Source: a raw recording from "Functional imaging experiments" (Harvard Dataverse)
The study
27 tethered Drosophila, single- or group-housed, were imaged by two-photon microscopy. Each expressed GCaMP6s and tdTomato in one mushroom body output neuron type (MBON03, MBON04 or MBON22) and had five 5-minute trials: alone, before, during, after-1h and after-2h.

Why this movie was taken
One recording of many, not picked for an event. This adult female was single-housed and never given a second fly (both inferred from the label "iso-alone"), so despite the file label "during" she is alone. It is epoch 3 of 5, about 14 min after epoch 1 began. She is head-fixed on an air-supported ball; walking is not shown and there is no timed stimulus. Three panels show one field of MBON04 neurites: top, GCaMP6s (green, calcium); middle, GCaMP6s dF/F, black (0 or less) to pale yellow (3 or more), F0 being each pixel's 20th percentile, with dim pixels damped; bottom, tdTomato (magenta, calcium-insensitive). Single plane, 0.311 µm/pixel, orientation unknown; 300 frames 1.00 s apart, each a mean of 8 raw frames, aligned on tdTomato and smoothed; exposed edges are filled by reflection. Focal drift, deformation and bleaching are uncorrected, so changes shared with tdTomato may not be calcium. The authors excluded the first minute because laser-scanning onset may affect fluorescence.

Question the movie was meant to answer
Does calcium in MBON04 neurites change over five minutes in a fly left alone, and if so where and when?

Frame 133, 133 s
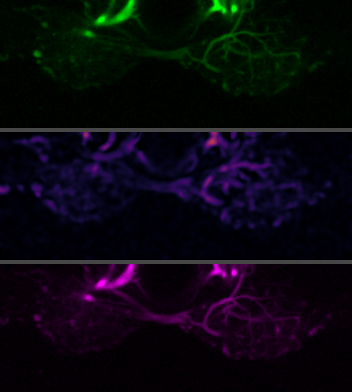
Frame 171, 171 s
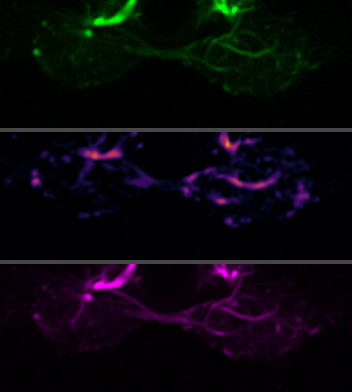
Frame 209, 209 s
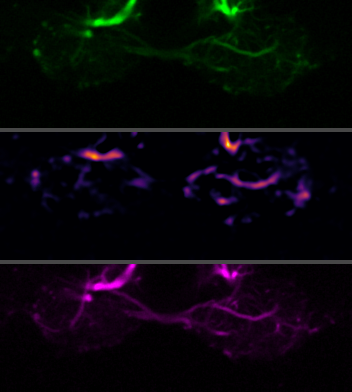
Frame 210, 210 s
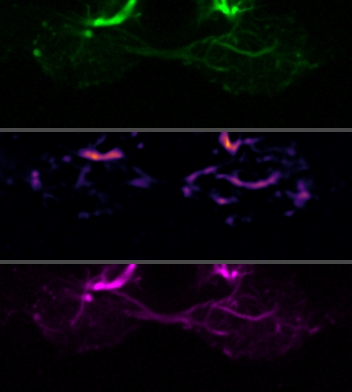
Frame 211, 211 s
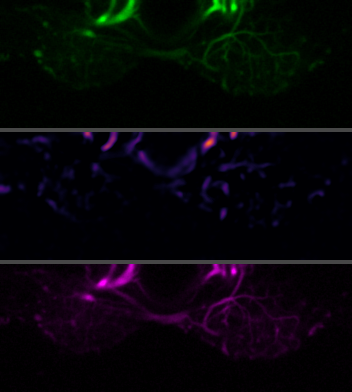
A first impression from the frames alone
Spontaneous, bilateral calcium episodes lasting tens of seconds in an isolated fly. Seen: with no timed stimulus, GCaMP6s relative to tdTomato rises from about 120 s, dips near 146 s, recovers by 158 s, peaks again near 180 and 190 s, falls by 209-225 s and rises again from 242 s. In the matched views at 232 and 292 s both arbors are about 1.5 times brighter, with tdTomato within 5% and the arc nearly unchanged. Recovery rules out bleaching as the sole cause. Inference: MBON04 moves between persistent low and high activity levels on both sides, probably through shared input or internal state. This endogenous variation is as large as many effects a social experiment would look for, so it matters for interpreting 'during' trials.

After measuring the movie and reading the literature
Memory-circuit neuron brightens when the brain moves less
In all five recordings of one undisturbed fly, the calcium signal of a memory-output neuron type drifted up and down by tens of percent on both sides of the brain and tended to be lower when the brain was rocking more, which may reflect the fly's own changing state but has not been separated fully from optical effects of that movement.

What cannot be tested here comes first: walking is not shown, there is no calcium-insensitive green indicator, only one plane was imaged, and all five epochs come from one fly. The intended internal control, the midline arc, is not clean.

A fly left alone does not hold the signal of its MBON04 neurites at one level. From about 120 s the green-to-red ratio of both arbors and the bridge steps up from 0.85 to 1.03 of its median, dips at 143-149 s, stays near 1.07 until about 200 s, falls to 0.87 by 220-241 s and climbs to 1.12 by 258-292 s. Both sides move together (r = 0.92).

The plane shifts constantly, so I compared frames whose tdTomato images nearly coincide. Between frames 232 and 292 green rises 1.35-fold on both sides while red rises 1.04- to 1.08-fold. Neighbouring matched frames differ by 0.035 log units, distant ones by 0.14-0.23. The first reader's observation stands, at 1.3-1.45 rather than 1.5-fold for its low-to-high comparison.

The four other epochs show similar episodes, most cleanly a 40% jump at 243 s in epoch 2. All five begin with a transient of about 40 s, within the first minute that the authors excluded.

In 5 of 5 epochs the ratio is lower when the brain rocks more (rho -0.54 to -0.92; 60 windows), against -0.29 at most when epochs are mismatched. The link survives near-identical focal planes and still frames, and the ratio does not follow momentary focus or movement.

Against this, the arc's ratio also falls with motion in 4 of 5 epochs, at 0.016-0.074 log units against 0.10-0.17 in the arbors; arbor minus arc still follows motion in 5 of 5. The link is weak in epoch 5 after detrending (-0.28) and in epoch 1 with 30-s windows (-0.38). Part of it may therefore be optical or global.

My reading, as inference, is that both signals reflect the animal's state. Published work places this neuron in a wake-promoting group, and spontaneous walking raises calcium widely in the fly brain (PMC10168698), the nearest known result. Rocking might mark rest, effort or feeding movements; which is unknown.

Synchrony between sides does not require shared input, since each MBON04 cell sends dense axons into both hemispheres.

For the social experiment, ratio changes of 30-50% (5th to 95th percentile) arise with no partner present, but no social trial was measured, so the comparison with social effects is untested. The source paper was not found; the record lists treadmill data that could settle the matter. I regard this as a modest new case of a known kind.

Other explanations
1. Motion-linked optics (depth, scattering, two-colour mismatch), about 20% as the main cause. For: the ratio covaries with motion amplitude, and so does the arc in 4 of 5 epochs. Against: persists in focus-matched pairs and still frames, no relation to momentary focus or movement, arc effect smaller. Small depth shifts within similarity 0.99 remain possible.

2. Laser, detector gain or background light, about 5%. Against: the arc does not follow equally in the same frames (238 to 275: arc green x0.99, arbors x1.28-1.30); altered background does not change the result.

3. Bleaching as sole cause, under 2%. Against: repeated recovery.

4. Laser-onset response. Probably explains the first ~40 s, high in 5 of 5 epochs, but not later steps at different times.

5. Non-neural physiology (flow, pH or temperature acting on GCaMP), about 8%. Not excluded; needs GFP or pH controls.

6. Unseen external stimulus as the trigger of real calcium changes, about 10%. Not excluded.

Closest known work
NEAREST: PMC10168698 (opened, passages only): spontaneous walking gives brain-wide calcium increases relative to rest or grooming, and it cites walking-correlated mushroom body dopamine neurons. Same: unstimulated, state-linked calcium in flies. Differs: a walk readout, whole-brain or neuron-class imaging; no MBON04 trace in the passages read. Left as new: tens-of-seconds episodes in MBON04 itself, and their inverse relation to brain motion, in one fly.

PMC4273436 (opened, passages): activating drivers of the glutamatergic MBON group that includes beta'2mp_bilateral suppresses sleep. Same neuron group; differs: activation and sleep behaviour, no ongoing calcium in the passages read.

PMC4637407 (opened, passages): the gamma5beta'2a/beta'2mp/beta'2mp_bilateral group is wake-promoting, and PAM dopamine neurons evoke calcium rises in it. Same group, calcium imaging; differs: evoked, not spontaneous.

PMC4273437 (opened, passages): anatomy; MBON04 has sparse beta'2mp dendrites and dense axons in both hemispheres. Bears on bilateral synchrony; no physiology.

PMC7582864 (opened; a search for calcium, GCaMP and MBON gave no match): social approach and the gamma lobe (abstract).

PMC4416108 (not opened, abstract only): odour tuning and learned plasticity in M4/6 MBONs.

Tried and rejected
- Ratio following momentary focus: r -0.15 to +0.15, rejected. Momentary movement: rho -0.14 to +0.04, rejected.
- Pure global gain change: not supported by the arc.
- Arc as a clean negative control: failed; it tracks motion in 4 of 5 epochs at smaller size.
- Duplicate frames: none. Saturation: about 0.1% of pixels per frame; all pixels that ever clip excluded.
- A common rocking period: not found (PC1 peaks at 10.4, 12, 16, 120 and 7.5 s), so only amplitude is claimed.
- The circular-shift null on 31-s smoothed traces was set aside because smoothing leaves few independent points; non-overlapping windows and mismatched-epoch pairing replaced it.
- Ratio outliers in epoch 4 near 35 and 180 s coincide with near-total loss of red signal and are not counted.
- PROCESSING: frames are means of 8 raw frames, rigidly aligned on tdTomato and smoothed. Averaging over 1 s cannot make changes lasting tens of seconds, and changing the background or gamma leaves the result. A single plane could mix in depth changes; that is not fully excluded. The middle panel's per-pixel F0 was not used, and it does mix focus with calcium. Whole movies were used, not excerpts, apart from the excluded first minute.

